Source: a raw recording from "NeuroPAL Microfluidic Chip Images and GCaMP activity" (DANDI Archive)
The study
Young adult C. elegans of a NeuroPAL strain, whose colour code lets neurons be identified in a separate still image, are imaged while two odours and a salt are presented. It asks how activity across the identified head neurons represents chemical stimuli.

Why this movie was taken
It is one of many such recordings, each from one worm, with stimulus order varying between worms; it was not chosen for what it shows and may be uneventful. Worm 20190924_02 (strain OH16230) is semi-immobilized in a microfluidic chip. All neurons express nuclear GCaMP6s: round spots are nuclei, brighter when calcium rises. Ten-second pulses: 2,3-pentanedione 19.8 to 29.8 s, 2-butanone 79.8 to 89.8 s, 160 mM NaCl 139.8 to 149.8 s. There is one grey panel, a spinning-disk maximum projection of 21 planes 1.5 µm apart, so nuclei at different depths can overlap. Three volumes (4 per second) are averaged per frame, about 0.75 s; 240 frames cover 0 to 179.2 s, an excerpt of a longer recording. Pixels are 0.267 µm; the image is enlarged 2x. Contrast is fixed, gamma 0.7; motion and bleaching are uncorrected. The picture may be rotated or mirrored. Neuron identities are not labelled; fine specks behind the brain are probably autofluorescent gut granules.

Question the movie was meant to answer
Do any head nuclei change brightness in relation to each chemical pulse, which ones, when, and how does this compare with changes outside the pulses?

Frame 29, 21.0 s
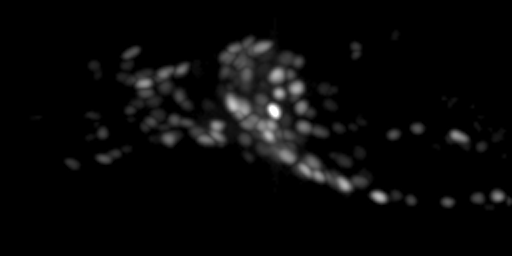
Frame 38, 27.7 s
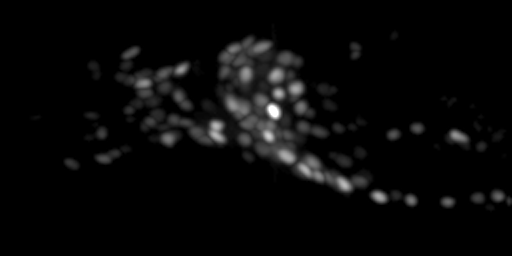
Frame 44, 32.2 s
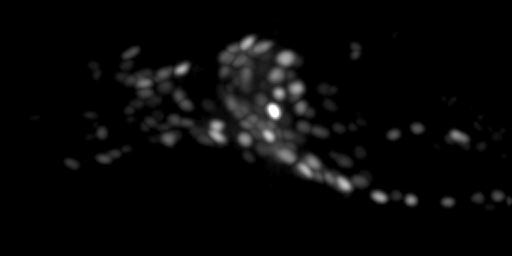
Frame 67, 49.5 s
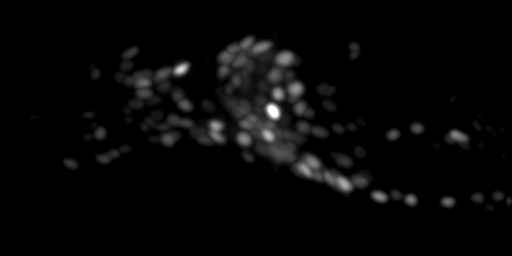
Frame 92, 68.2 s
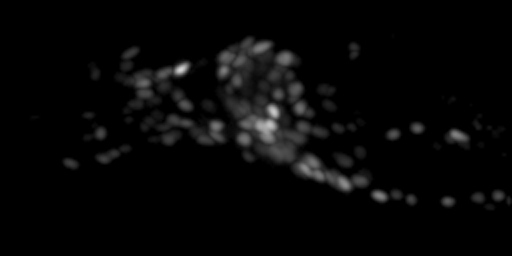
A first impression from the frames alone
Two cells turned on by salt also rise when an odour is removed, suggesting a shared 'worse conditions' signal. Seen: at 35.2 s, after pentanedione ends, the ventral end of the elongated anterior dorsal column is bright. That is about where the strong salt response appears at 143-148 s, so the note 7 OFF candidate and the salt-activated cell may be one cell. Separately, the large dorsal-posterior nucleus is bright from 32.2 s after pentanedione, modestly at 91.5-96.7 s after butanone, and again during salt at 143-148 s, dimming by 153 s. Inference: these cells may encode loss of an attractant and arrival of high salt alike, a valence-like sign, as AWB- or ASH-like sensory cells or shared downstream partners could. The notes treat odour and salt cells as separate sets and do not draw this link.

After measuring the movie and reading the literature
Salt-activated worm neurons also respond to odour removal
In one worm, three of six head nuclei that switch on with salt also brighten a few seconds after an odour is taken away, but two of them follow only one odour each, and across five other worms the link is no more common than chance, so it looks more like known odour-off, salt-sensing cells than a general 'things got worse' alarm.

Recurrence came out against the claim: in five other worms 3 of 49 salt-activated nuclei had their largest other rise just after an odour ended, with 2.0 expected (p 0.32). Identity, depth, repeated pulses and a blank-switch control could not be tested. What follows is therefore about one worm.

The first reader suspected that a cell brightening after 2,3-pentanedione is withdrawn is the one that later brightens in salt, and that a large dorsal-posterior nucleus does both too. The pixels support this. The 'elongated' nucleus is two nuclei: the upper (P) responds to pentanedione, the lower (S) to salt. With P's decay subtracted, the rise at about 35 s lies within about 1 px of the salt spot and has its shape (r 0.87), at 40% of its size. The dorsal-posterior nucleus (DP) has its three largest rises at 31.5, 91.5 and 143.2 s: end of odour one, end of odour two, start of salt. Among 90 regions this has p 0.023, but DP also rises at 24.8, 42 and 60 s. A faint third nucleus, Q, is activated after butanone and by salt, not after pentanedione. In all, 3 of 6 salt-ON nuclei were tied to odour removal (p 0.030; thresholds set after seeing this worm).

S follows pentanedione removal and Q butanone removal. Two of three cells thus keep the odours apart, which argues against a common 'conditions got worse' code. Only DP fits it, and no other worm of five shows its triple response. One worm (rec_16006548) has a butanone-OFF and a pentanedione-OFF salt-ON nucleus (2 of 10, p 0.117), but also 3 cells tied to odour onset.

Could the data processing produce this? The maximum projection discards depth, so S at 35 s and in salt might be two stacked nuclei. Averaging to 0.75 s blurs latency but cannot create rises of this size. The excerpt holds one pulse per stimulus.

The best explanation is known tuning. ASEL and AWC respond to removal of benzaldehyde and also to salt; AWB is salt-ON and odour-OFF; butanone is sensed by AWC-ON and low pentanedione by AWC-OFF. Which cells S, Q and DP are is untested, and coincidence with spontaneous activity remains a serious rival. The nearest paper opened is PMC4577979. The source NeuroPAL paper could not be opened, so it may already plot these responses.

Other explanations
(a) Shared 'worse conditions' code, as first proposed. For: DP, 1 of 3 cells, rises at both offsets and at salt, within-worm corrected p 0.023. Against: 2 of 3 cells (S, Q) follow one odour only; DP rises outside events and late in pentanedione; triple in 0 of 5 other worms; aversiveness of this salt step not tested. About 0.08, for DP only.
(b) S is ASEL: salt-ON, slow after odour removal; published odour was benzaldehyde. Within the 0.5.
(c) S is AWB: salt-ON at 50 mM and activated by odour removal. Within the 0.5.
(d) Different nuclei at different depth at 35 s and in salt. Lateral centroids agree to about 1 px, depth is lost in the projection. About 0.15.
(e) Spontaneous activity or network state coinciding with offsets. The other-worm test (3 of 49, p 0.32) and the oscillator (43,247) favour this; S and Q being otherwise quiet speaks against. About 0.22.
(f) Flow-switch or pressure artefact. None of the three rises at salt OFF and the odour-onset steps are small, but no blank switch exists. About 0.05.

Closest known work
PMC4577979 (opened, passages), Leinwand 2015: nearest. ASEL and AWB, besides AWC, respond to benzaldehyde removal; ASEL senses salt directly; AWC responds to salt through ASE. Same: single neuron classes that are odour-OFF and salt-ON, with ASEL slow. Differs: benzaldehyde, +50 mM salt, one cell class at a time. Left as new: only that three unidentified nuclei in one worm show odour-OFF and salt-ON together for pentanedione, butanone and 160 mM salt, one of them to both odours.
PMC8045692 (opened, passages), review: AWB salt-ON and activated on removal; 2-butanone AWC-ON, low 2,3-pentanedione AWC-OFF; ASEL salt-ON.
PMC6894930 (opened, passages): AIA as an integrated positive-valence interneuron; opposite sign, no odour-OFF/salt-ON cell.
PMC8367385 (opened, no matching passage): neuron tracking and identification method.

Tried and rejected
One registration call failed on an argument, rerun. Loose 35% threshold: salt-ON and pentanedione-OFF overlap was 4 ROIs, against pseudo-offset overlaps with mean 1.3 and maximum 4, so not decisive. Uniform chance estimate of 0.4 replaced by deduplicated cells and an empirical null, which weakened the result and removed the repeat claim. Claimed repeat in rec_16006539 withdrawn (1.7-unit step). Uncorrected 0.4% shift test for DP replaced by p 0.023. Oscillator (43,247) rejected. Central salt spot (107,279) overlaps a saturating nucleus and was not used. The null windows and thresholds were chosen after seeing this worm, so its p values are optimistic.

